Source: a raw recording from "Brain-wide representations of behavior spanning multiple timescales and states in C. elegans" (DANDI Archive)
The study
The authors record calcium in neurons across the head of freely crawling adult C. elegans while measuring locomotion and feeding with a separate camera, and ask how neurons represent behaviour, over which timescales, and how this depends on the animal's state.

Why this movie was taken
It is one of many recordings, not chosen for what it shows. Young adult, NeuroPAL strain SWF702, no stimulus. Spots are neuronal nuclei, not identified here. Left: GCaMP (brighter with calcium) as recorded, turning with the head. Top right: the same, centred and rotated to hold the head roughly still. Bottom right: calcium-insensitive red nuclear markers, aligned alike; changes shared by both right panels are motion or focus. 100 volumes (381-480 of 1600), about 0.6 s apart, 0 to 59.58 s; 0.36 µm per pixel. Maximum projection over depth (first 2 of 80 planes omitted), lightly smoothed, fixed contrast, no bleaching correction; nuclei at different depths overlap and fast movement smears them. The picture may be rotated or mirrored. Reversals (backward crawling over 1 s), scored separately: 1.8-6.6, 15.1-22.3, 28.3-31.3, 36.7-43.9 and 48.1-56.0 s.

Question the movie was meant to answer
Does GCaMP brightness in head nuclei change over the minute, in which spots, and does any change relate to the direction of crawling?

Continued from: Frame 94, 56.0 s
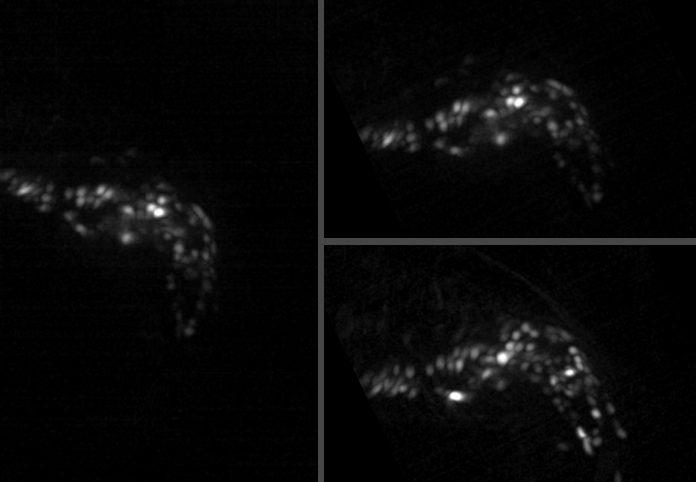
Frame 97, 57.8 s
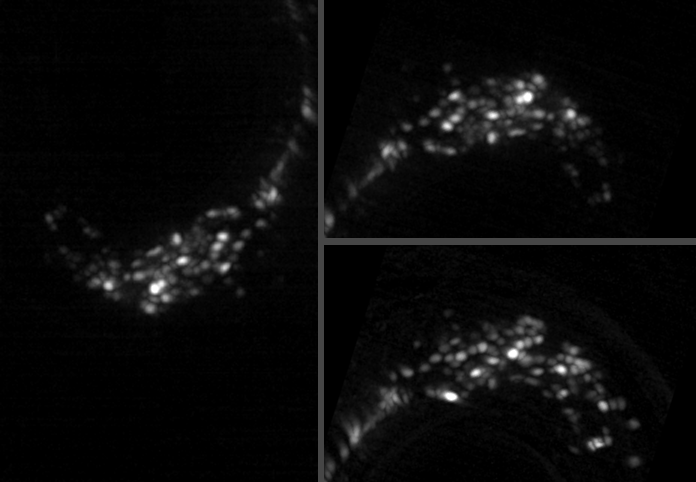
The worm ends its fifth reversal and at once turns ventrally again: within 1.8 s the head's long axis swings by roughly 140° while the ventral arch persists. The ventral drive seen late in backing therefore carries through the switch, as after the fourth reversal. Neck nuclei smear sideways in both channels at 57.2 s, then along the body axis by 57.8 s, probably as forward crawling pulls the neck round behind the head.

The ventral nucleus is sharp and bright again by 56.6 s, together with its red marker, confirming that its faintness at 56.0 s was focus. Relative to red it then slips from about 2.1 to 1.8 by 57.8 s, so its calcium begins to fall within two seconds of the reversal's end, as it did around 45 s. The anterior nucleus doubles from 56.0 to 57.8 s, though red in its cluster rises too; the timing repeats that after the fourth reversal and supports a forward- or turn-associated signal. Posterior nuclei also stand out more by 57.8 s, possibly a renewed forward-associated rise, though unfolding rows may expose them. The central pair stays at the top of the display range.

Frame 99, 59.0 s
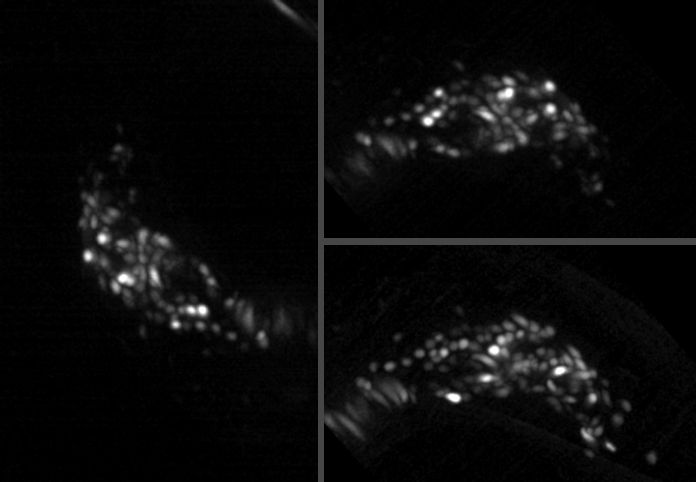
The worm drives forward through its fifth post-reversal turn: the head's long axis swings ventrally by roughly another 60°, with the arch held. The neck sweeps sideways by 59.0 s, stretching its nuclei in both channels. A separate streak now lies across from the head on its ventral side, probably the worm's own body, consistent with an omega turn.

The posterior pair brightens stepwise to rival the central pair by 59.0 s, without a matching red gain. This is about 3 s after the reversal ended, as at 34.3-34.9 and 46.3 s, so a delayed forward-associated calcium rise gains support, although the opening rows may reduce overlap. A dorsal anterior nucleus also brightens by 59.0 s without matching red. If it is the cell seen at 7.8-10.2 s, forward or turn association becomes plausible again. The anterior nucleus strengthens similarly, while the ventral nucleus falls to about 1.6 relative to its red by 58.4 s and becomes inconspicuous, fitting a decay after reversals. The central pair remains at the top of the display range, but its saturated core is smaller than during the reversal, so a slow decline is likely.

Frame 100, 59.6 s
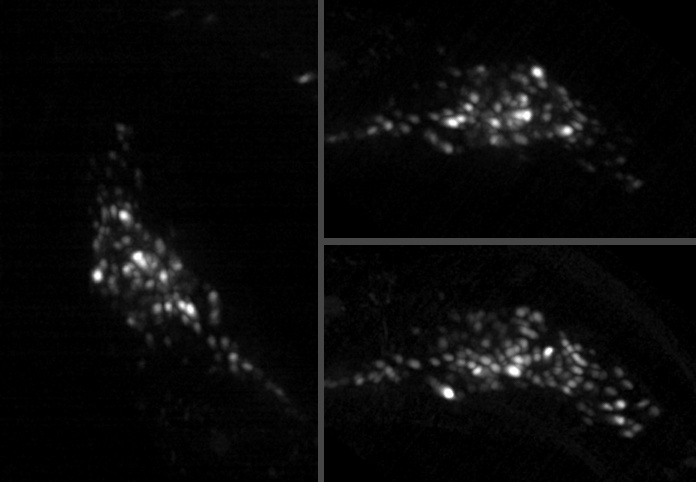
The worm is still turning forward, but its neck now slows and its ventral arch relaxes: cord and neck nuclei stretched at 59.0 s are mostly compact again, and the nose opens outward. The ventral and dorsal posterior rows close over the presumed pharyngeal gap within one volume, probably through roll as well as unbending. The streak across from the head resolves into small separate spots, as expected of nuclei in the worm's own body, again consistent with an omega turn.

The posterior pair stays bright although the rows have closed, which weakens my suggestion that their opening caused its rise and favours a delayed forward-associated calcium increase. Both anterior nuclei also remain prominent without matching red gains, though forward and turn association cannot be separated here. The ventral nucleus shows no clear return. The central pair is still at the top of the display range, so its brightness here does not mean that it ignores direction. The minute therefore offers opposed sets of candidates: a ventral nucleus and central pair that build up while the worm backs, and posterior and anterior nuclei that quieten in long reversals and recover afterwards.

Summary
The head ganglia of this crawling worm combine circuits that set crawling direction with motor neurons that bend the head and neck; nuclear GCaMP reports their calcium with a lag. Over the minute the worm alternated forward crawling with five scored reversals (1.8-6.6, 15.1-22.3, 28.3-31.3, 36.7-43.9 and 48.1-56.0 s). In the third, fourth and fifth reversals its head swung about 145-180° toward dorsal while backing, probably retracing its curved track. The last four reversals ended in ventral turns of 140° or more (side inferred from the nerve-cord file), at 22-27, 31-36, 43-47 and 56-60 s. In the fourth and fifth the ventral hook began before backing ended, probably as ventral neck muscle was recruited early.

GCaMP changed in a minority of nuclei, with no ganglion-wide surge. A ventral nucleus and a central pair built up during reversals and decayed slowly afterwards, whereas a posterior pair and an anterior nucleus faded in the long fourth and fifth reversals and recovered within about 3 s of their end. Identities, and whether each is the same cell throughout, remain unproven.

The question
Yes for several nuclei, within the limits of one minute and a projected image. The ventral nucleus is the best reversal candidate: its GCaMP relative to its own red marker rose from about 0.6 to 1.0 in the first reversal, 0.8 to 1.9 in the second, 1.2 to 2.2 in the fourth and 1.6 to about 2.1 in the fifth, changed little in the short third, and fell in each forward interval, while surrounding nuclei stayed flat. Its visible fading within reversals (21.7, 40.9, 53-56 s) was matched by red, so it was focus or depth. The central pair brightened in the first two reversals; from about 19 s it was at the top of the display range, so its apparent constancy is uninformative, but its saturated area grew in the fourth and fifth reversals and shrank between them. The posterior pair is the best forward candidate: it faded during the first, second, fourth and fifth reversals, with a delay of one to several seconds, and rose about 3 s after the last three (34, 46 and 59 s). Similarly placed nuclei in two other worms of the dataset also dimmed during reversals. The anterior nucleus fell in the fourth and fifth reversals but rose in the first, so forward crawling alone does not explain it. Smear, overlap, roll and cells leaving view still call for three-dimensional tracking of unclipped traces.

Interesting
1. Ventral bending starts before the fourth and fifth reversals end (42.7-43.3 and 56.0 s) and persists through the switch. The turn may be prepared during backing; RIV and SMD head motor neurons have been implicated in the ventral turn, and longer reversals more often end in omega turns (PMC3614513). I am fairly sure of the timing, not the neurons. NeuroPAL identification, lagged correlation with neck curvature and silencing of these cells would test it.

2. The ventral nucleus ramps during backing and needs many seconds to decay, so after a forward crawl its level still depends on the previous reversals: about 0.8 before the second, but 1.2-1.6 before the later ones. It may integrate time spent reversing, or simply have slow nuclear calcium. Confidence in the ramp is moderate. Fitting rise and decay times across the full recording, against reversal length, would separate these.

3. The posterior pair and the anterior nucleus recover together after the last reversals, yet the anterior one was low before the second reversal and high during the first. The pair may follow the forward state and the anterior nucleus turning or slower arousal. Confidence is low to moderate. Comparing both after reversals with and without turns, against speed and curvature, would test it.

